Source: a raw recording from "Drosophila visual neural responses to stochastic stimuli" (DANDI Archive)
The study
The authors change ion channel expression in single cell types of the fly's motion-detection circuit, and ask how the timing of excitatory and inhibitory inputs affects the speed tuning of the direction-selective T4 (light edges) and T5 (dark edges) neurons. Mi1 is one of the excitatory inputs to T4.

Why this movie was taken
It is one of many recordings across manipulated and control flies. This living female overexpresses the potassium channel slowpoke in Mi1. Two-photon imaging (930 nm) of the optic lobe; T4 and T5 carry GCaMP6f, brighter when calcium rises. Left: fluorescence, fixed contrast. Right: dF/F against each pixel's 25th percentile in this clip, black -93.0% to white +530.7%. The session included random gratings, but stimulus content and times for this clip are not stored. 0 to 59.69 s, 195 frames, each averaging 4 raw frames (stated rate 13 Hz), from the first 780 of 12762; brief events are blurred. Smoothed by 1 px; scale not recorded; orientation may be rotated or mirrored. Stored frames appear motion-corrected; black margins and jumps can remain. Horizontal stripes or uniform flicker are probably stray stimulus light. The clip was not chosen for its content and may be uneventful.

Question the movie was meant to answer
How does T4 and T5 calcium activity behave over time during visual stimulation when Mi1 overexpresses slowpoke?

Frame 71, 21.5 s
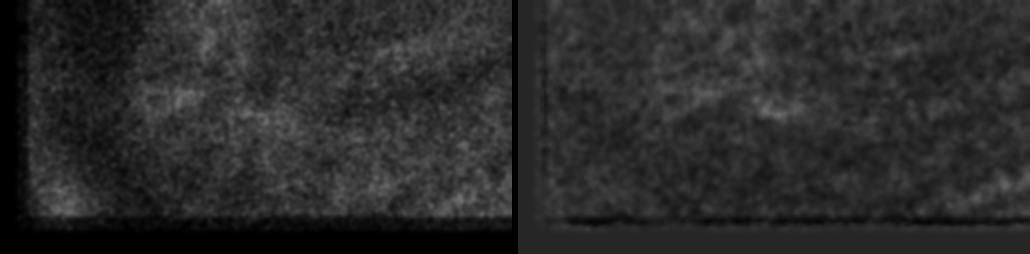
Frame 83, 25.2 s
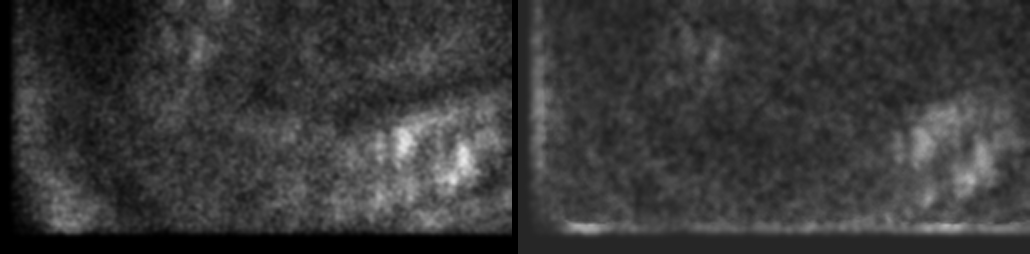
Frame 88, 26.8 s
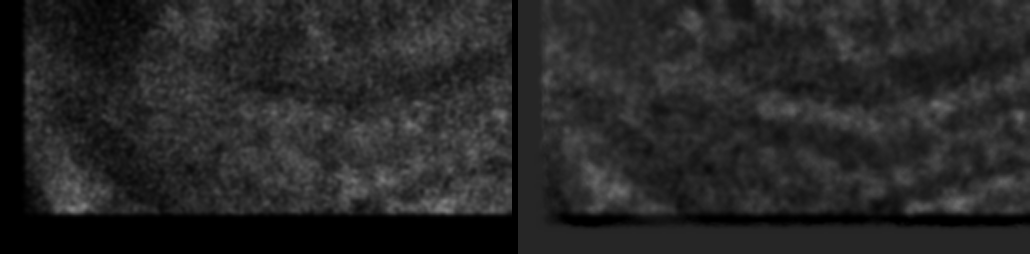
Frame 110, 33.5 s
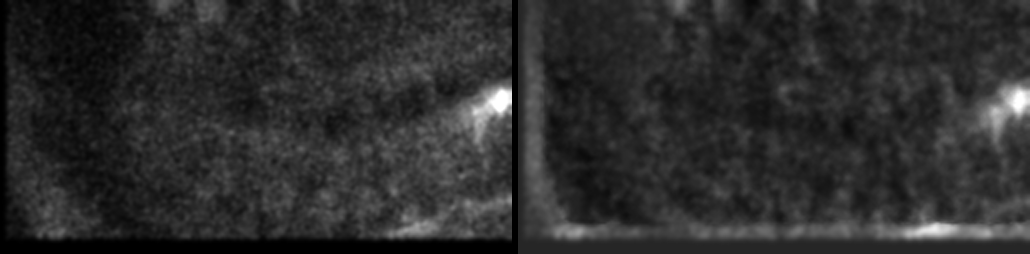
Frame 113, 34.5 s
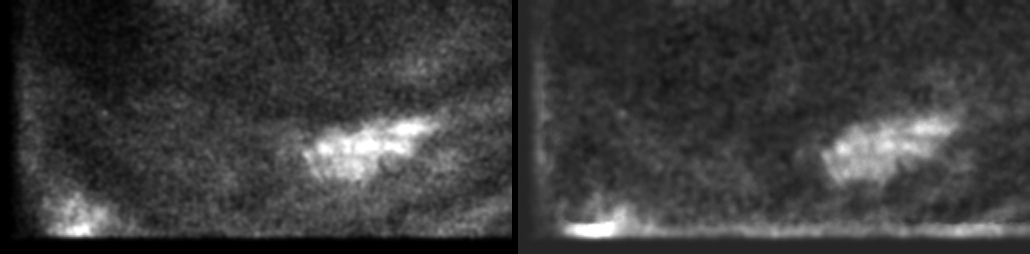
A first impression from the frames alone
The wavy process keeps raised calcium in alternate pauses: a state lasting about 10 s. Seen: the wavy process stands out in nearly every sampled frame from 15.1 to 23.7 s and weakly from 35.7 to 42.5 s, but not at 26.8-32.3 s and hardly at 51-58 s. A weak remnant at 49.2 s has mostly gone by 51.1 s. The raised pauses follow the bouts in which the corner responds strongly. Image alignment is a poor explanation, because the borders sit inward in the first raised pause and outward in the second, and outward in the quiet one too. Established: GCaMP6f decays far faster than 10 s, so indicator decay alone would not hold the signal. Inference: tonic input could persist, for example from the luminance or stationary edge left on the screen, or the neurites could have a slow depolarized state. Slow Mi1 repolarization or its opposite under slowpoke is untested.

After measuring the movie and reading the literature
Some motion-detector patches stay active in alternate pauses
A small patch of the fly's motion-detecting nerve fibres stays raised and fluctuating for up to about ten seconds in two of five pauses between stimuli, and other patches do so at the same times in two of three control flies, so the added potassium channel is not needed and something left on the screen is the likely, but untested, cause.

The cause cannot be tested directly: the stimulus log and eye position are missing, and 60 s contain only two raised pauses. What follows separates what is seen from what is inferred.

T4 and T5 neurons are expected to fire when edges move and fall silent afterwards. Here an arch-shaped process stays raised from about 14 to 24 s and from 36 to 45 s, but is low before 9 s, from 28 to 33 s, and from 50 to 58 s: two of five pauses. The stored frames still contained shifts that followed the borders. After tissue registration the arch excess over adjacent neuropil is 12, 245, 18, 225 and 18 raw units; in border-matched pairs it is 223 against 29. A diffuse rise of about 50 units accompanies it but is too small to account for it. Averaging four frames cannot create the plateau, though it could merge brief events.

The other flies matter most. All six movies show sweeps near 12, 24, 34 and 46 s, so the stimulus sequence is shared. After removing each pause's common offset, blocks at least 25% brighter in P2 and P4 than elsewhere number 35 here, 21 in another slowpoke fly, and 91 and 23 in two controls; the next-best choice of pauses gives 1 to 9. One control has none and one slowpoke fly moves too much. So 4 of 6 movies, including 2 of 3 controls, show it. Slowpoke in Mi1 is not needed; whether it alters size or decay is untested. Against this reading, raw counts were two to five times inflated by the diffuse rise, and an over-strong offset subtraction removes the preference in the main movie.

Slow indicator decay is contradicted by an internal comparison: after 47 s the arch responds strongly and is back near zero in the next frame, while after 12 and 35 s it stays up. The raised state fluctuates and re-peaks, which suggests renewed input more than a latched depolarisation, but does not exclude one.

I infer that the screen is left brighter in P2 and P4 and keeps driving some sites. Mi1 is reported to hold a plateau in light, yet control T4/T5 hardly respond to full-field flashes (PMC13211874). Retinal movement over static contrast (PMC10103069) is possible, but most sites respond in mid-sweep, so a left or right screen border is not generally supported.

The source paper could not be opened; its abstract does not mention activity between stimuli. I found no print report of such sparse T4/T5 sites. The observation is sound; its cause is probably the stimulus and remains untested.

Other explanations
1. Alignment or focus change. For: stored frames not fully aligned. In rec_15982835 site brightness correlates -0.8 with template match, which may be focus or may be the bright site itself spoiling the match. Against: border-matched excess 223 against 29; same pauses in two controls with about 0.5-0.8 px residual motion. Depth was not recorded. About 4%.
2. Stray screen light. For: near-uniform step in the same pauses, and it inflated the raw block counts. The row-stripe test was inconclusive. Against: step of 19-54 units, arch excess over adjacent tissue about 210. Explains the haze, not the sites. About 5% as whole explanation.
3. GCaMP6f decay. For: raised pauses follow strong bouts and the second excess declines. Against: the arch drops within one frame after its 47 s response. About 2%.
4. Intrinsic long depolarised state of neurites, triggered by one type of bout. For: duration; a polarity-triggered state would also be synchronous across flies, so synchrony does not exclude it. Against: fluctuation and re-peaking in the pause. About 9%.
5. Slowpoke in Mi1 as cause. Against: present in 2 of 3 controls. Under 3% as a necessary cause; an effect on size or decay is untested.
6. Retinal movements over static contrast, a form of the best explanation. For: PMC10103069; fluctuations. Against: eye position not recorded; synchrony between sites in one movie ranged from -0.29 to 0.75, and a left/right border is not generally supported. Undecided.

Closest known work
Nearest: PMC13211874 (opened). ON and OFF edges in four directions start every T4/T5 recording there; Mi1 keeps a plateau during 5 s light and returns to baseline at light-off; control T4/T5 hardly respond to full-field flashes; T4 responds to light onset when C2 or C3 is blocked. Same: GCaMP6f in T4/T5, and a sustained light response in a T4 input. Left as new: sparse T4/T5 sites staying raised for up to ten seconds between sweeps in unmanipulated flies; not found in the passages read, and somewhat at odds with the weak flash responses.
PMC10103069 (opened): small retinal saccades before stationary scenes activate HS/VS cells. Differs: electrophysiology downstream of T4/T5, no comparison of alternate pauses.
PMC8371135 (opened): Tm9 shows sustained responses to OFF flashes, and calcium baseline limits what can be seen. Differs: input to T5, opposite polarity.
PMC6917495 (opened) and PMC5582866 (opened): static bars and flicker; the passages found do not describe ten-second local persistence.

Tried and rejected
First trace without tissue registration mixed position and activity; replaced by masked registration and border matching.
Raw block counts were inflated by the diffuse rise: offset subtraction cut 84 to 35, 102 to 21, 360 to 91 and 44 to 23.
At a looser 15% threshold after subtraction, P2+P4 still leads in those four movies, but less clearly (69 against 11, 66 against 7, 134 against 23, 32 against 19). With 75th-percentile subtraction the main movie no longer favours P2+P4 at 15% or 25%.
Screen-border prediction (sites at the ends of sweeps): not generally met.
Stripe test for projector light: row noise only slightly greater in raised pauses (main 10.1 and 10.0 against 7.7-9.2; rec_15982835 9.5 and 9.3 against 7.7-8.2; no change in rec_15983404), so inconclusive.
Site fluctuation against residual motion: inconsistent in sign.
Not attempted: slowpoke against control amplitude (two usable or partly usable slowpoke flies beside this one, different planes).
Processing: averaging four raw frames and 1 px smoothing cannot create a ten-second plateau, but can blur separate brief events into one. The dF/F panel's 25th-percentile baseline was not used. The 60 s excerpt limits the claim to two raised pauses. It is a single plane, not a projection, so depth shifts cannot be fully excluded.

